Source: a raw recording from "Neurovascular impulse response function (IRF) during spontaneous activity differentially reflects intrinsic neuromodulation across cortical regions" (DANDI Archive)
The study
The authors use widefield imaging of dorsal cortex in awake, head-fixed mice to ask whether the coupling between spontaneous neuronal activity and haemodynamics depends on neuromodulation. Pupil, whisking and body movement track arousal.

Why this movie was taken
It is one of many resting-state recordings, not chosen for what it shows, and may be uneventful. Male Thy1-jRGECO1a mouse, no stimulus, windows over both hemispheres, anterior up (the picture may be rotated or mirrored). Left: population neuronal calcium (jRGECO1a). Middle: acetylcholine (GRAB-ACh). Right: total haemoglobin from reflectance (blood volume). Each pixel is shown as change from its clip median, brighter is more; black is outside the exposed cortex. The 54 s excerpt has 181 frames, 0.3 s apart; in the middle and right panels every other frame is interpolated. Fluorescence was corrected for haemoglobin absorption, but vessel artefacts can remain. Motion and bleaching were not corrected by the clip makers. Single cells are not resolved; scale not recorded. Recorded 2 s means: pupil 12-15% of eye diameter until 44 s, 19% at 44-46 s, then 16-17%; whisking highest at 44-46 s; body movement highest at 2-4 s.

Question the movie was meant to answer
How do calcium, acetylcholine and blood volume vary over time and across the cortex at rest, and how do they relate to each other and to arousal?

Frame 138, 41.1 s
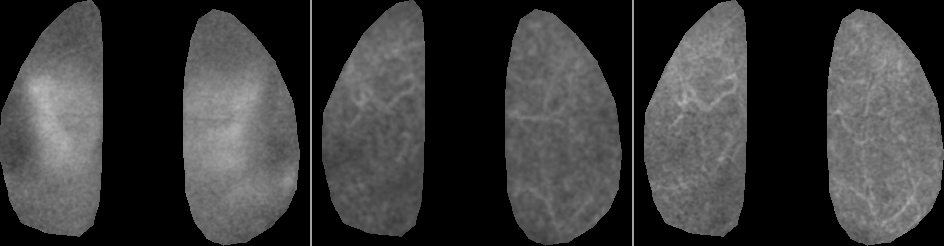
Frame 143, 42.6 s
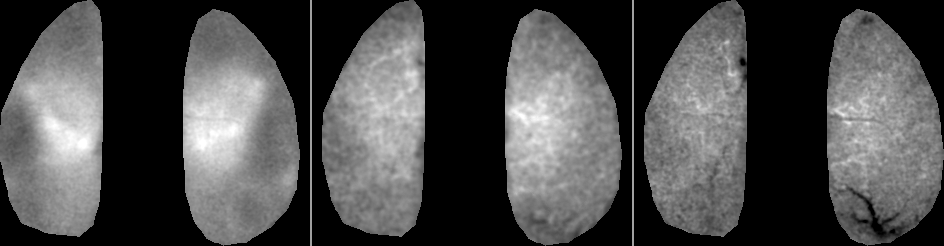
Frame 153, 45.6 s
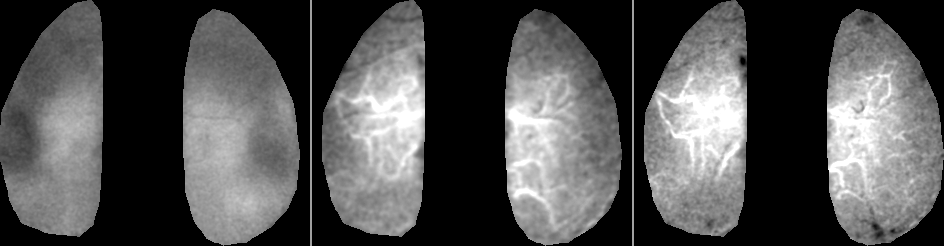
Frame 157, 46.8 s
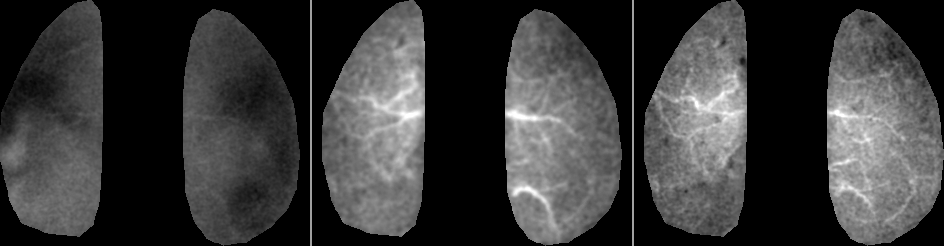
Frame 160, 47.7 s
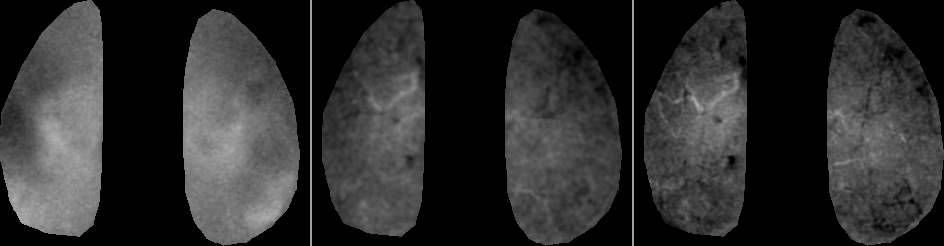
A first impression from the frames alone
Whisking peaks while lateral cortex stays near rest and central-medial cortex holds its strongest activity. Seen: the burst that begins at 41.7 s lasts about four seconds, whereas earlier central-medial bursts usually last about one. It keeps a sharp lateral border (42.6-45.6 s), with lateral cortex near or below rest, although the recorded whisking is highest at 44-46 s. Known: whisking and arousal usually activate barrel cortex and raise dorsal cortex broadly. Inference: this may be a network state such as partial waking from drowsiness, internally driven, rather than a sensory or motor whisking response. Cholinergic or inhibitory suppression of lateral cortex is another possibility.

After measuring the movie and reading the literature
During whisking, inner cortex rises more than outer
When this resting mouse whisked most, the inner part of its cortex became far more active than the outer part, but the outer part rose too, and the same map appears in this mouse with wide pupils, so a special drowsy state is not needed to explain it.

First, what could not be tested: no EEG, face video, frame-rate whisking or atlas was available, so the drowsiness reading and area names rest on indirect evidence. One movie, rec_16137805, goes against the general pattern: lateral cortex rose nearly as much as medial (3.8 vs 4.9%).

The medial half of the observation holds, for one event. Medial cortex of both hemispheres stays above +3% dF/F from 41.7 to 45.9 s, against 0.3-0.9 s for the ten other bursts. It peaks at about 10.9%, clipped by the display, with a steep lateral border. That border is standing organisation: other medial events have the same map (r=0.96), and the lateral patches form their own modules.

The lateral half mostly fails. Lateral cortex averaged +1.7% (left) and +2.6% (right), its highest for any non-overlapping 4.2 s window. It looks dark because the display is scaled to a far larger medial signal (inference). Only left lateral at 44.4-45.9 s is near zero. Whisking does not peak apart from calcium either: it is 0.11 then 0.12 in the two bins holding the medial burst, although 2 s averaging could hide a lag.

The drowsy-state reading meets a direct counter-example. In the same mouse at pupil 54-64% (rec_16137725, 14-20 s), a whisking bout gives the same map (r=0.93). Across the five two-hemisphere movies, medial exceeds lateral in 25 of 25 top-whisking bins, one movie being weak; with the one-hemisphere movie it is 28 of 30. Bins within a movie are not independent, and regions in other mice were placed by eye.

Lateral calcium rose less than a linear fit predicts, but so it did in the wide-pupil bout, so this is not special to the event. Weaker whisking bins at small pupil left lateral cortex near rest in five of six cases, with medial cortex also low; a modest effect of pupil on lateral gain is therefore not excluded.

Best explanation, about 80%: an ordinary movement and arousal bout, with whisking marking a wider event that drives medial, presumed limb/trunk, cortex more than lateral, presumed whisker, cortex. The cause is inferred; the accelerometer shows no gross movement. The nearest paper opened, PMC10592480, reports strong limb-region increases with movement in widefield jRGECO1a; whisking alone recruits 3-8% of barrel neurons (PMC6565743), and whisking bouts come with body twitches and pupil dilation (PMC13326863). The source paper was not found. Little is left as new.

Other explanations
(a) Partial waking from drowsiness or another small-pupil network state (about 8%). For: pupil 12-15% before, 19% at 44-46 s; lateral near rest in five of six weaker small-pupil whisking bins, though medial is also only 0-2% there. Against: same map in the same mouse at pupil 54-64%; short medial events with the same map throughout this clip (r=0.96). The direct test (EEG, face video, all runs) could not be run.

(b) Active suppression or restraint of lateral cortex (about 5%). For: lateral is below the linear prediction here. Against: the same shortfall occurs in the wide-pupil bout, and other medial-high frames also tend below the line (mean residual -0.39/-0.06 here, -0.51/-0.28 in 16137725), so the linear model itself is poor; the lateral mean is the clip's highest. GRAB-ACh is about three times smaller laterally (2.2-2.3 vs 7.2-7.3%), but that panel carries vessel pattern and is weak evidence.

(c) Optical, haemodynamic or display artefact (about 7%). Display scaling explains the 'below rest' impression (inference). A dim window edge is not supported: lateral signal varies more than medial at low whisking (SD 1.8-1.9 vs 1.4). Haemoglobin error does not explain the burst: medial calcium is near peak at 42 s while medial HbT peaks at about 46 s, and leftover absorption would darken medial cortex.

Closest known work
Nearest opened: PMC10592480 (passages), widefield Thy1-jRGECO1a in awake mice. Same: forepaw and hindpaw regions increase strongly with movement; startle or twitch events transiently activate broader sensory regions; modules fluctuate independently at rest. Differs: keyed to locomotion and grooming; no whisking-only map in the passages read.

PMC6565743 (passages): 3% of L2/3 and 8% of L5 barrel neurons rise at whisking onset at rest; running adds more. Same: weak barrel recruitment by whisking alone. Differs: two-photon, one area.

PMC13326863 (passages): spontaneous whisking bouts come with whole-body twitches and pupil dilation. Differs: auditory cortex.

PMC11177117 (passages): widefield jRGECO1a with GRAB-ACh; whisker air puff activates contralateral barrel cortex within view. Differs: evoked response, no spontaneous whisking map.

PMC6063730 (passages): reduced membrane-potential variance and PV/Sst firing in active states. Differs: single cells.

PMC10238096 (opened; only references matched): its abstract says cholinergic axons track whisker movement and pupil.

Left as new: a side-by-side whisking map of medial and lateral cortex in a few clips, an expected combination of the above and not a new phenomenon.

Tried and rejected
Absolute lateral suppression: rejected, lateral 4.2 s mean is the clip's highest. Sub-linear lateral growth as a special feature of this burst: rejected, it also appears in 16137725. Damped lateral fluctuation in the burst: not distinct here (percentiles 0.36, 0.18); left only in 16137725 (0.01), right 0.38. Small-pupil specificity of the map: against, 16137725. One-event dependence of the whisking correlation: weaker but positive without 40-48 s. Window-edge insensitivity: not supported. Averaging and excerpting: 2 s behaviour bins can hide a true lag and make whisking and calcium look simultaneous; subtracting each pixel's clip median makes 'rest' relative, so low-whisking bins were used as a second baseline; one 54 s excerpt gives one burst; lateral regions in other movies were placed by eye, partly from the whisking maps themselves, which favours the pattern there, whereas those of this mouse were set before the test. Significance: the circular-shift p is at its floor (0.04) for most regions and above 0.05 for lateral left in 16137752, lateral right in 16137730, and both lateral and right medial in 16137746.

